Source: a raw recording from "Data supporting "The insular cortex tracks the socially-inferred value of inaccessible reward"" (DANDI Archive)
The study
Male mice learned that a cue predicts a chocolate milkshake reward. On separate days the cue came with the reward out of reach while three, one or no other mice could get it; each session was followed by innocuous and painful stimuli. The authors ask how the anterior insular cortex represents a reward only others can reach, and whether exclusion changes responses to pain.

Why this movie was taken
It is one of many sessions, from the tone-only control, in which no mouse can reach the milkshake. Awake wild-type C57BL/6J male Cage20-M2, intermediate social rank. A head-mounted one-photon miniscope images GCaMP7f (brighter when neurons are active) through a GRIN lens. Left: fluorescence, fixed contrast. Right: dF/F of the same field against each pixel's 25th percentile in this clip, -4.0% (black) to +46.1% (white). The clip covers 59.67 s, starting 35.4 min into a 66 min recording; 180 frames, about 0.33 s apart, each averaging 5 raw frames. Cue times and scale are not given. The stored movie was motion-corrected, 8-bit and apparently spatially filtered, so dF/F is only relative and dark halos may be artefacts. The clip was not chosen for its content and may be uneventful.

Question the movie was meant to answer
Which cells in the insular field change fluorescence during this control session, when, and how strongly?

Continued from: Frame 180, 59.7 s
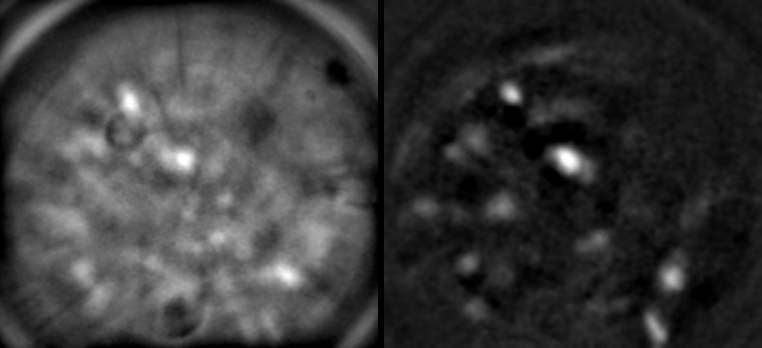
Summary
When an insular neuron fires, calcium enters, GCaMP7f brightens, and the signal fades as calcium is pumped out, so brightness tracks recent spiking. For the whole minute, sparse neurons took turns in bouts lasting seconds, with no field-wide event. The central trio was active at 0 s, then cleared calcium as the upper cluster became active (4-9 s). A neuron just below that cluster climbed to about 16 s, followed by a broad, probably overlapping source (21-24 s). Several marginal sources rose together near 26 s, and a neuron opposite the upper cluster rose at 28-30 s. Later bouts came from the round edge neuron (38-39 s), a different round neuron inward of it (46 and 48-51 s), the lower-centre pair (45 s), an upper-cluster neuron (48, 54 and 57 s), a two-part source opposite (53-55 s) and a group on the edge-pair side (54-55 s). The upper central source was strong at the end, at the site of the opening trio's third cell. Signals typically took about 5 s to halve, and a similar 4.4 s in another mouse's tone-only session. In mouse visual cortex the indicator's median is about 0.1 s after a stimulus ends [PMC10060165], so the declines probably include continued, reduced firing, though calcium buffering by the indicator could also slow them.

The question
Partly answered. The movie shows which sources changed and when, to within about a third of a second. Bouts reached or nearly reached the top of the scale (about 46% dF/F) in two central cells (0 s), the neuron below the upper cluster (15-20 s), the inner round neuron (48-51 s), the two-part source (53-55 s), an upper-cluster neuron (56.7 s) and the upper central source (56-60 s). Others peaked near 35-43%, including the broad source (23 s), the neuron opposite the upper cluster (29.7 s), the round edge neuron (39 s) and the lower-centre pair (45 s). Many were weaker. Exact strength is uncertain: the scale saturates, the baseline comes from this clip, filtering leaves halos, and sources overlap. Without cue times or a matched analysis of the exclusion sessions, no change can be tied to the cue or to the absence of reward.

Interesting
1. The same sites fire repeatedly. The upper central site was active at 0, 42 and 52-60 s, the lower cell of the upper cluster at 9 and 55 s, and a marginal site at 34 and 59 s. Recurrent ongoing activity, or responses to body state or movement, could explain this. Confidence is moderate, because overlapping cells may share a site. Extract cells across the full session and align them to cues, licking, breathing and locomotion.

2. Neighbours were twice recruited within about a second (25-26 and 54-55 s), and each group later dimmed broadly together. Shared local input is possible, but shuffling each cell's timing produces equal clustering by chance, so confidence is low. Sideways movement is too small to be the cause; out-of-focus light remains possible. Compare correlation against distance with time-shifted data over the whole session, then confirm with two-photon imaging.

3. Thin processes often faded before their presumed somata (50-53 and 57-58 s). Calcium signals decay faster in dendrites than in somata in mouse visual cortex [PMC6974354], but weak signals also vanish first and several assignments were doubtful. Confidence is low. Sparse labelling with fast two-photon imaging of soma and dendrite would test it.

